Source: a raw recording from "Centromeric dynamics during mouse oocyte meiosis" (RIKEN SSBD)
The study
A collection of confocal time-lapses of mouse oocytes on SUMO, PIAS ligases, Sgo2 and PP2A at centromeres, and on centromeric cohesion.

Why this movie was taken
It is one of several recordings of oocytes expressing mNeonGreen-PIAS(dn)-Rec8f-CENP-C, a dominant-negative PIAS tethered to kinetochores through what is, by its name, a cleavable Rec8 fragment. Companion recordings use a version named non-cleavable (nc). Nobody chose this one for what it shows, so it may be uneventful. Left panel: fluorescence, a maximum projection of 10 planes 2.6 µm apart; green is mNeonGreen on the fusion, magenta is H2B-mCherry (chromosomes). Right panel: transmitted light, middle plane only. 147 frames, about 6.02 min apart, 0 to 879 min; 0.119 µm per pixel, field 30 µm. The stage at the first frame is not recorded. Whole-field jumps are probably the microscope re-centring. Images are smoothed, gamma 0.8, with one fixed contrast per channel, so a weak channel can show mostly background; bleaching is uncorrected. Four frames are missing and black. Projection hides depth.
Question the movie was meant to answer (inferred from the record): how do the chromosomes and the tethered fusion behave over time in an oocyte carrying the cleavable-named construct?

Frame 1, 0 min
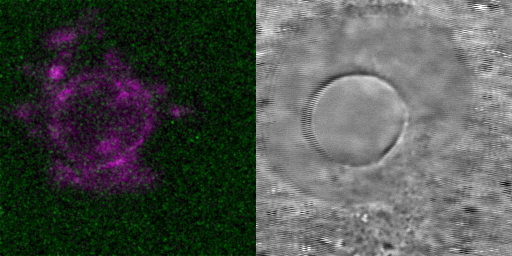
The oocyte is still in prophase I arrest, with its germinal vesicle intact. In transmitted light the large smooth nucleus surrounds a single nucleolus about 11 µm across, with granular cytoplasm outside. H2B-mCherry marks chromatin that rims the nucleolus and gathers in patches on it and nearby in the nucleoplasm. This resembles the surrounded-nucleolus state that, in other work, goes with transcriptional silencing and readiness to resume meiosis.

On resumption, a mouse oocyte normally breaks down its nuclear envelope, condenses its bivalents, builds a spindle over several hours, and then separates homologues and extrudes a polar body. Separase triggers that separation by cutting Rec8 cohesin along the arms, while Sgo2–PP2A keeps pericentromeric Rec8 dephosphorylated and uncut, so sister chromatids stay together until meiosis II.

The experiment places a dominant-negative PIAS, a blocker of SUMO ligase activity, at kinetochores through CENP-C. The Rec8 fragment in the linker presumably lets separase cut it free at anaphase, so loss of mNeonGreen from kinetochores could report cleavage, and the interference would be confined to meiosis I.

No centromeric mNeonGreen foci stand out from the noise yet. The fusion may be scarce, still accumulating, or diffuse; this frame cannot say which.

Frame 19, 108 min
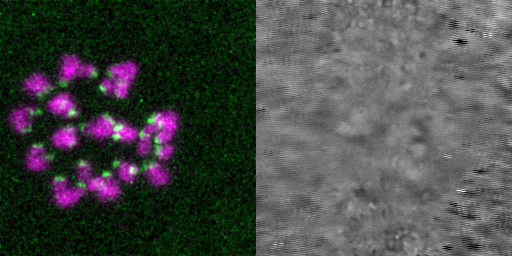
The oocyte has resumed meiosis. The germinal vesicle boundary, still partly visible at 18 min, is gone by 24 min and the nucleolus has shrunk to a small remnant, consistent with CDK1-driven nuclear envelope breakdown. The chromatin, still threadlike and around the nucleolus at 18 min, gathers into a compact mass, then resolves by 72–108 min into brighter, separate bodies. These are bivalents condensing and individualizing, though some still overlap in projection.

Bright mNeonGreen foci follow breakdown closely: at most a few faint ones at 24 min, about 25 at 30 min, and close to full brightness by 36 min. Many later lie in pairs or at chromosome ends, as expected for kinetochores on telocentric mouse chromosomes. So sudden an appearance favours recruitment of an existing pool over slow synthesis alone. A companion oocyte that kept its germinal vesicle for nearly two hours of imaging likewise gained foci only at about the time of breakdown. Breakdown probably gives cytoplasmic fusion access to centromeres, or mitotic kinases strengthen CENP-C binding.

From 36 to 108 min the bivalents spread apart, with a sparse centre. In other mouse oocytes, early spindle microtubules push chromosomes outward like this, but no spindle is labelled here. Foci persist, so there is no sign of cleavage yet.

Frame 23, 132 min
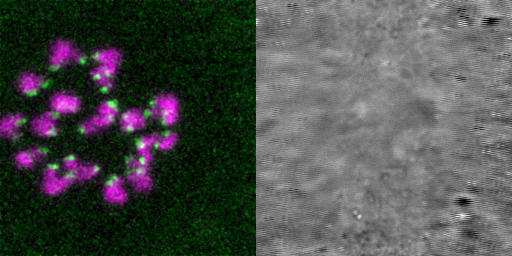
The oocyte remains in early prometaphase I: its bivalents stay dispersed over about 20 µm, without gathering onto a plate, while individual ones turn and change neighbours. Two bivalents whose centromeres touched in the middle at 108 min come apart by 120 min, whereas two on one side of the array draw together and overlap by 126 min. Such small, uncoordinated moves fit chromosomes being jostled by an unlabelled, still-forming microtubule array, with few stable kinetochore attachments, though attachment cannot be seen here.

Around the periphery, many mNeonGreen-marked centromeres face the sparse interior while the arms point outward. In other mouse oocytes, bivalents riding on the surface of the early spindle adopt this arrangement, so it strengthens the earlier suggestion that microtubules occupy the centre.

The fusion persists at centromeres. Individual foci brighten and fade as bivalents turn, and there is no concerted loss, as expected if separase is still inhibited well before anaphase.

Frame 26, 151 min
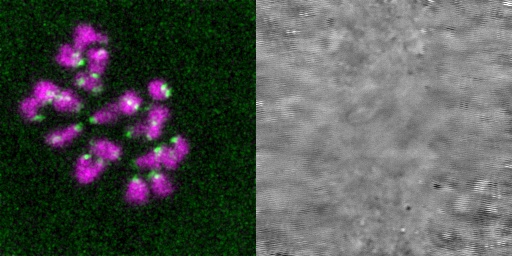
The oocyte is still in prometaphase I, and its bivalents keep rearranging without forming a plate. The array stays about 20 µm across, but the sparse middle narrows as individual bivalents shift. One at the edge moves inward between 144 and 151 min, so its leading centromere comes to lie about 2 µm from that of a central bivalent. A compact body that overlapped the central group at 138 min is clear of it by 151 min. This most likely resolves a projection overlap; one such case is not evidence that homologues have separated.

These uneven moves fit unstable, changing microtubule contacts. A few elongated bivalents show mNeonGreen foci near opposite ends, as expected if homologous kinetochores face opposite ways, but tension cannot be judged from this. The inward-facing pattern noted earlier is less regular: the compact body now points its paired foci outward, so a simple belt around the spindle fits less well.

Centromeric fusion persists, with no concerted loss to suggest separase cleavage.

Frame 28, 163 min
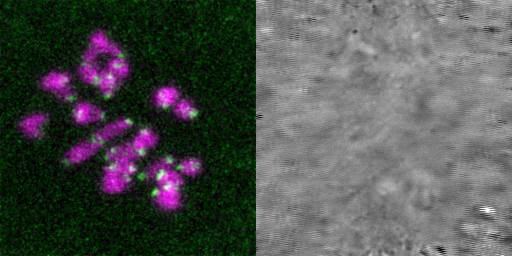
The oocyte remains in prometaphase I, but a few bivalents are now acquiring a common orientation while the array as a whole stays scattered. The central bivalent separates from the bright body overlapping its end at 151 min, and by 157 min it shows mNeonGreen foci at both tips. This identifies an elongated bivalent with homologous centromeres facing opposite ways, rather than a chromosome splitting. Its inner centromere approaches that of the neighbouring elongated bivalent, closing a gap of about 2 µm to roughly 1 µm at 157 min and apparent contact at 163 min. The two now lie end to end along nearly one axis, possibly on shared microtubules in an emerging bipolar array. Stretching by opposed pulling is plausible, but rotation into the image plane would also lengthen them.

Elsewhere the clustered bivalents loosen and one drifts outward alone, so there is still no congression. Some foci look dimmer at 163 min while others stay bright: uneven change that does not indicate separase cleavage.

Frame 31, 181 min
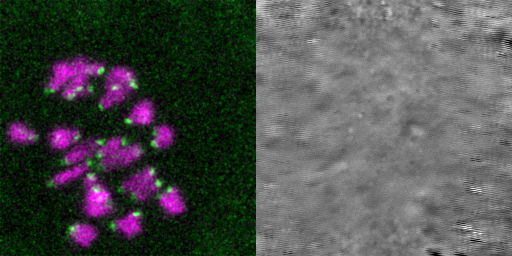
The oocyte is still in prometaphase I, but more of its outer bivalents now turn their centromeres toward the middle of the array. Of the two on one flank, one had an outward-facing mNeonGreen focus at 163 min; by 181 min both carry foci on their inner sides, and several other peripheral bivalents do the same. This revives the belt-like arrangement that seemed less regular at 151 min, and fits kinetochores engaging microtubules in the interior, probably laterally. One inner focus sits at a tapered chromatin tip, which hints at pulling.

The two end-to-end bivalents overlap at 169 min and then lie nearly parallel, side by side, with foci near both ends of each. Their earlier contact was therefore transient, while a shared axis persists, supporting local bipolar organization. The crowded lower group spreads into separate bodies, but the array remains about 21 µm across without a plate. Bright centromeric fusion persists, giving no sign of separase cleavage.

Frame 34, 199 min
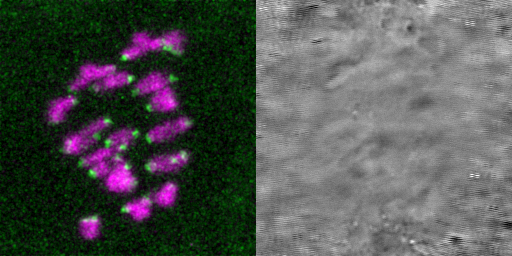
The oocyte remains in prometaphase I, but its bivalents now show the clearest common orientation so far. By 193–199 min at least six lie roughly parallel, on both flanks and in the centre, several with mNeonGreen foci at opposite ends. The broad body in the lower flank at 181 min becomes a slim bivalent about 5 µm long, and a similar one lies parallel beside it. This fits homologous kinetochores being drawn toward opposite poles of an unlabelled bipolar spindle, and makes the inward-facing pattern of 181 min less general. A focus sitting just beyond its chromatin tip hints at pulling, though rotation into view would also lengthen bivalents.

The array does not shorten along this shared axis: it spans about 18 µm at 181 min and 20 µm at 199 min, and about 21–23 µm across it. Orientation is therefore improving without congression. An outlying bivalent rejoins the others, one remains isolated, and there is no plate. Centromeric fusion persists, so no cleavage is evident.

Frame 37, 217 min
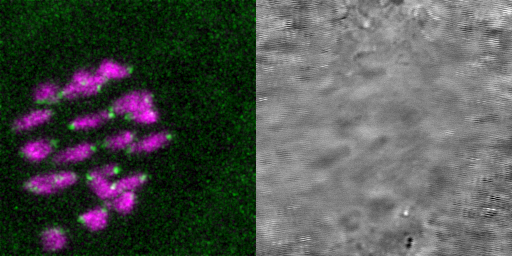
The oocyte remains in late prometaphase I, with bivalents now biorienting in appearance but not congressing. By 211–217 min at least eight slim bivalents lie parallel in rows, two or more end to end. Several carry mNeonGreen foci at opposite tips, as expected when homologous kinetochores are drawn toward opposite poles. This order holds over two successive frames, so it strengthens the case for an unlabelled bipolar spindle along that axis.

The crowded central group loosens on one side, while a cluster near the lower flank stays tangled. A bivalent unseen at 199 min appears outside the array at 205 min, probably from beyond the imaged depth, and looks longer and aligned at 211 min. The rounded outlier is still unaligned, unless it is seen end-on.

The array still spans about 19–22 µm along the shared axis, so the new order has not yet brought the bivalents to a common equator. Bright centromeric fusion persists and bivalents remain whole, giving no sign of separase activity.

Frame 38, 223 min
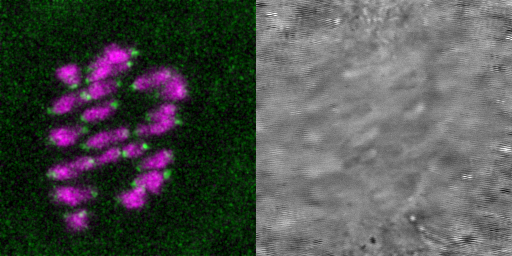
The oocyte's bivalents are extending their common alignment to the last tangled region, while still not congressing, so the oocyte stays in late prometaphase I. The cluster near the lower flank comes apart into separate bivalents, most of them now roughly parallel to the rest. A short one inside that cluster becomes clearly distinct, with bright mNeonGreen foci at both tips, as expected if its homologous kinetochores face opposite poles of the unlabelled spindle.

Neighbouring bivalents also slide past one another: two that lay nearly end to end on one side now overlap side by side, still along the shared axis. This fits orientation becoming stable before position does, probably through uneven pulling or lateral microtubule contacts. An extra body beside the rounded outlier cannot be traced and may have been hidden by overlap or depth.

The array still spans about 20 µm along the axis, with no plate. Fusion remains at centromeres and homologues stay joined, so separase activity is not evident.

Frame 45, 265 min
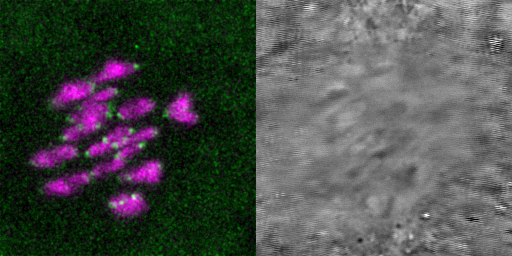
The oocyte is still in late prometaphase I, but its bivalents now occupy the interior they had largely surrounded. At 223 min gaps separate the flanks. Flanking bivalents shift inward in uneven steps, and by 259–265 min several slim ones lie tightly side by side in the centre, with mNeonGreen foci near opposite ends. Bivalents that rode on the surface of the unlabelled spindle have probably entered it, perhaps exchanging lateral contacts for end-on ones, although projection could also superimpose bivalents at different depths.

Orientation also improves locally: a rounded bivalent on one flank shows foci at both ends by 241 min. The curved mass on the other flank resolves into two bodies; by 265 min one aligns near the group, while the other stays isolated, its visible focus facing inward. A body at the lower edge is also unaligned.

Congression is thus partial: the array still spans roughly 17–20 µm each way, without a plate. Centromeric fusion persists, with no sign of cleavage.

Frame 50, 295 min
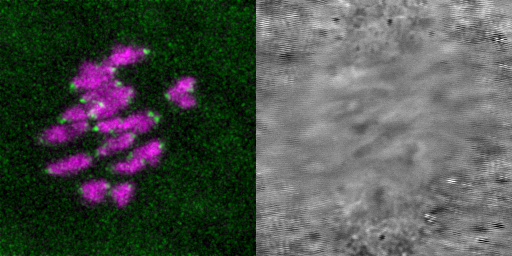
The oocyte's bivalents are packing side by side but have not yet clearly congressed, so it stays in late prometaphase I. Most now stack in a broad, ragged band, with mNeonGreen foci near opposite ends. The main group nevertheless stays roughly 16–18 µm long on the shared axis and 18 µm across it, as at 265 min, tightening only briefly around 283 min. Orientation is therefore well established while position is still poorly balanced between the poles; some bivalents remain offset and no tight plate exists.

The bivalent nearest the outlier has moved inward, leaving the outlier about 4 µm from the group. The outlier shows foci on opposing sides at 283 and 295 min, so its homologues may face opposite ways without its having congressed.

The unaligned lower body resolves into two by 289 min. One carries foci on opposite sides, favouring two overlapping bivalents over separated homologues, though this is not conclusive. Centromeric fusion persists, with no concerted loss suggesting cleavage.

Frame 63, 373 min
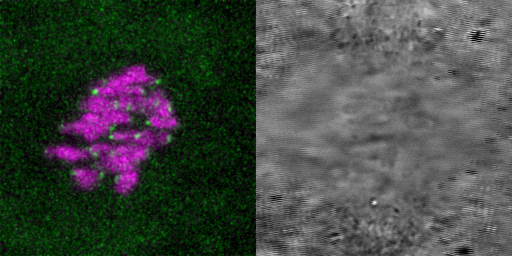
The oocyte is gathering its bivalents into one group but is still in late prometaphase I, because they have not balanced between the poles. The main group is about 14 µm long on the shared axis at 301–313 min, but bivalents then slide outward on both flanks and the array spans about 20 µm at 325–337 min. Such excursions by still-aligned bivalents suggest that opposed pulls, or chromosome-arm pushing forces, remain uneven.

The long-isolated bivalent finally joins. Its gap closes between 307 and 337 min, partly because other bivalents move out toward it, and by 349–361 min it lies within a cluster on that flank. The array then shortens to about 15 µm in both directions. At 373 min overlapping bivalents hide much of the parallel order; tilting of the unlabelled spindle could contribute.

mNeonGreen foci persist on both flanks and inside the group. They have dimmed gradually to roughly two thirds of their early brightness, without any concerted step or homologue separation. Oocytes carrying the non-cleavable-named fusion dim in much the same way before anaphase, so this slow fade points to bleaching, depth or slow turnover rather than separase.

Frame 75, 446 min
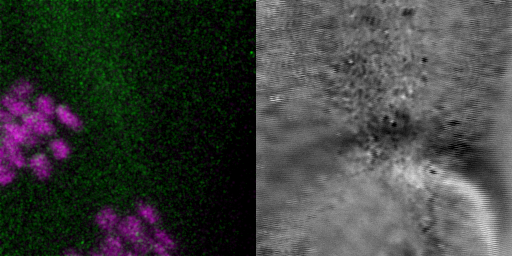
The oocyte has entered anaphase I. The single array of 433 min is already two groups by 440 min, with centres about 10 µm apart, and they are at least 17 µm apart at 446 min, parting at about 1 µm/min. APC/C has presumably triggered separase to cut arm Rec8, letting homologues part about 7 h after envelope breakdown. No tight plate came first: bivalents stayed in a loose array about 14–16 µm long with two bodies at one margin. In other mouse oocytes, rare misaligned bivalents likewise do not block the first division (PMC3898714).

The shared axis had tilted by 421–433 min, together with faint fibres in the granule-free zone, which probably mark the spindle turning; the groups separate roughly along it. One group now lies inside a rounded cortical bulge beside an indentation, as expected for early polar body extrusion.

The mNeonGreen foci, already faded to about half by 433 min, drop further as homologues part: roughly 18 are detectable at 433 min, ten at 440 min, and only a few pale ones at 446 min. The timing fits separase cutting the linker. Yet foci also weaken for a frame or two at anaphase in oocytes with the non-cleavable-named fusion, as chromosomes move in depth and out of the field, so the drop alone does not show cleavage.

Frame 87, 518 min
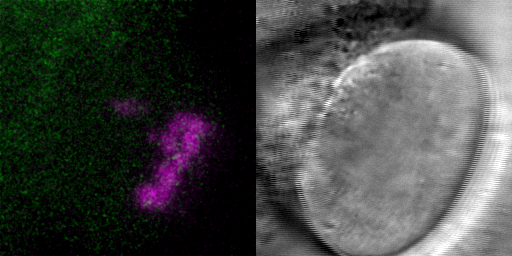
The oocyte completes the visible part of anaphase I and pinches off its first polar body. The two homologue groups move rapidly from about 17 µm apart to nearly 30 µm by 464–470 min, which fits spindle elongation, and then lie about 24–25 µm apart; both are partly outside the field, so these are minimum values. Polar body rounding or rotation could explain the later approach.

The indentation deepens between granular oocyte cytoplasm and smooth bulge, and by 518 min a sharp outline surrounds an oval polar body about 22 by 25 µm. Actomyosin contraction presumably drives this, though membrane closure cannot be confirmed. Polar body chromosomes form a bar about 11 µm long; one faint body nearer the oocyte may be a laggard or lie at another depth. The retained group is still compact at 506 min, as expected when meiosis II follows without an interphase nucleus.

The polar body set shows no clear array of mNeonGreen foci, at most a couple of weak spots, and the retained set is mostly out of view. An oocyte with the non-cleavable-named fusion keeps distinct foci on its polar body chromosomes at this stage, so bleaching alone is an unlikely cause and release by separase is favoured. The case is not closed: three other oocytes with the cleavable-named fusion regain foci on their retained sets within about an hour of anaphase, so loss is not a constant outcome.

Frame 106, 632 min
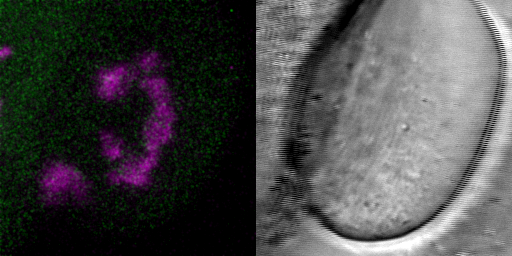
The two products of meiosis I now behave as condensed, separate chromosome sets. In the polar body, the single bar breaks into two main clusters with a body between them by 536 min, and at 548–554 min at least five bodies are scattered. They then draw together again, forming by 578–584 min an elongated bar about 17 µm long with a side branch, before reopening at 596 min into an open arc about 16 µm long around a chromatin-poor centre. So the chromosomes are not simply drifting apart: residual or new microtubules probably still gather and release them, although polar body rotation could also change how the set projects. The arc then holds with little change. Softer outlines at 632 min could mean partial decondensation, but depth blur would look the same.

The cluster that ends beside the polar body's neck belongs to this set. It can be followed from the body lying nearest the oocyte at 536 min, through one end of the bar, to its separate position at 596 min.

The oocyte's own set edges into view from about 548–560 min and is clearest at 572–602 min as a loose cluster of bodies just across the border. This fits entry into meiosis II without a nucleus, though no metaphase plate is seen before it drifts out of view. The border is now a smooth, continuous line, which supports completed cytokinesis without proving it. No clear centromeric mNeonGreen foci are seen on either set; sister cohesion cannot be resolved.

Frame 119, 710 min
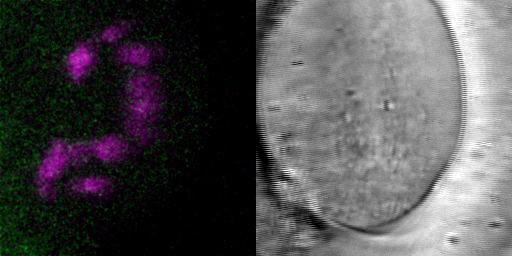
The polar body's chromosomes spread slowly into discrete clumps and stay condensed enough to follow, with no sign of re-forming a nucleus. The H2B-mCherry arc becomes beaded. Its lower tip detaches as a separate elongated body by 656 min, while the small body inside the curve merges with its lower part by 674–686 min, though overlap at different depths could mimic this. Gaps also open near the top, but the chromatin-poor centre persists. This gradual loosening fits chromosomes without a strong bipolar spindle, perhaps held around residual microtubules.

The cluster near the neck keeps moving with the arc and lies inside the polar body's outline, and a faint chromatin link joins them by 710 min, so this part of the set is being drawn back toward the rest.

The polar body turns slightly and shows a smooth edge on its oocyte side, again consistent with completed cytokinesis. The oocyte's own set leaves view by 644 min, so its meiosis II state cannot be judged. Centromeric mNeonGreen remains absent from the visible set.

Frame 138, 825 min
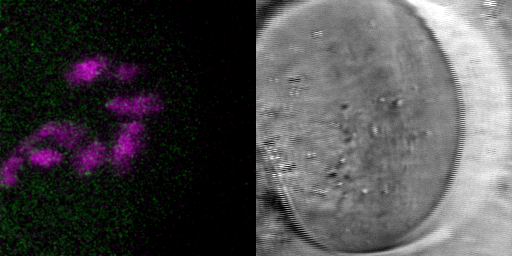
The polar body's chromosomes keep loosening into separate condensed clumps, still without re-forming a nucleus. The faint chromatin link to the lower cluster is gone by 728 min. The long curved segment thins in its middle and by 807 min has split into a bar and an oblique rod. At least seven bodies are now distinct, so most probably still hold several of the 20 dyads expected. Their well-defined outlines weaken my 632 min suggestion of partial decondensation.

The chromatin-poor centre narrows as the segments shift inward, which fits weak or residual microtubule support, although polar body rotation could also foreshorten it.

Faint mNeonGreen patches appear at some chromatin edges and tips. They are hardly above noise around 750–760 min but clearly exceed it at 801–813 min, so a little fusion does sit at probable centromeres. Fresh fusion may have bound after separase activity fell, or a remnant may have come into better focus. Other oocytes with the same fusion regain foci on their retained sets much sooner, so rebinding is plausible.

A small bright body near the border at 807 min is gone by 825 min and cannot be assigned to either cell.

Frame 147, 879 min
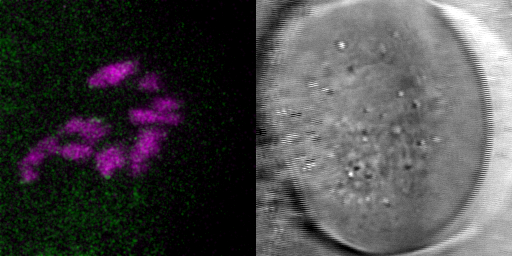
The polar body's chromosomes stay condensed and now largely hold their arrangement, spanning about 19 µm with no sign of a re-forming nucleus or a plate. The main change is local: the bar on the side away from the oocyte becomes two-lobed by 843 min and ends as two overlapping rods, as if clustered chromosomes are loosening further, although rotation could expose the same fork. With so little net motion, organised spindle forces are probably weak.

Faint mNeonGreen spots recur at the same chromatin tips, notably the ends of the uppermost rod and the outer tip of a lower clump. This strengthens the case for fusion at centromeres, so it is not wholly absent after anaphase. New fusion may have bound once separase activity fell, or some may have escaped cleavage and become easier to see in better focus.

The marked loss around anaphase still fits cleavage without proving it, and the oocyte's meiosis II state remains unseen.

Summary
At the start the oocyte is arrested in prophase I. Its germinal vesicle breaks down between 18 and 24 min, and mNeonGreen fusion loads onto centromeres within about ten minutes; by 108 min separate bivalents have formed. They spread out, with many centromeres facing inward, as if surrounding an unlabelled early spindle. From about 193 min most line up along one axis, homologous centromeres at opposite ends, which suggests biorientation. Position lags behind orientation: bivalents enter the interior by 265 min, the array still spans about 20 µm at 337 min, and the last outlier joins only at about 349–361 min. No tight plate forms.

Between 433 and 440 min, about 7 h after envelope breakdown, the array splits into two groups. APC/C and separase presumably drive this by cutting arm Rec8. The groups reach nearly 30 µm apart by 464–470 min, and a polar body is outlined by 518 min. Its chromosomes scatter, regather into a bar at about 580 min, open into an arc, and loosen into condensed clumps until 879 min, without a nucleus. The oocyte's own set appears only briefly, so its meiosis II state is unknown.

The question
The movie answers this partly. The chromosomes are clear: bivalents align slowly and imperfectly, then separate, and a polar body forms (163, 265, 440 and 518 min). The fusion occupies centromeres throughout prometaphase and fades slowly to about half, much as in oocytes with the non-cleavable-named fusion, so that fade does not report separase. Foci then drop as homologues part (440–446 min) and stay near background on the polar body set until faint spots appear at 801–879 min. An oocyte with the non-cleavable-named fusion keeps clear polar body foci, so bleaching alone is an unlikely cause and cleavage is favoured here. But three companion oocytes with the cleavable-named fusion regain centromeric foci on their retained sets within about an hour of anaphase. Cleavage is therefore neither proved nor shown to be lasting, and focus and depth add doubt. Without an untethered control the effect of PIAS interference cannot be judged. Sister cohesion is unresolved.

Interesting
1. The oocyte enters anaphase from a loose array about 14–16 µm long, wider than most arrays in companions of either construct (roughly 10–13 µm when seen side-on). The missing plate is therefore fairly certain, though tilt could broaden it, and it is not a constant effect of the fusion. In other mouse oocytes, rare misaligned bivalents do not block the first division (PMC3898714). Label tubulin and Mad2, and score cold-stable attachments and aneuploidy.

2. Fusion is lost around anaphase here but returns in other oocytes with the same construct. Separase may cut the linker and fresh cytoplasmic fusion rebind through CENP-C, or part may escape: in mouse oocytes Sgo2 delays cutting of Rec8 at the centromere core until after telophase I (PMC8629431). Confidence is moderate that return is real, low on mechanism. Photobleach the centromeric pool at metaphase I and again after anaphase, block translation, and compare both constructs in 3D with Sgo2 depleted.

3. Anaphase comes about 7 h after envelope breakdown here and in three cleavable companions, but at just under 6 h in two oocytes with the non-cleavable-named fusion. The sample is small and comes from different sessions, so confidence is low. Time anaphase in many matched oocytes, with Mad2 labelled, to test whether the two fusions differ in checkpoint signalling.

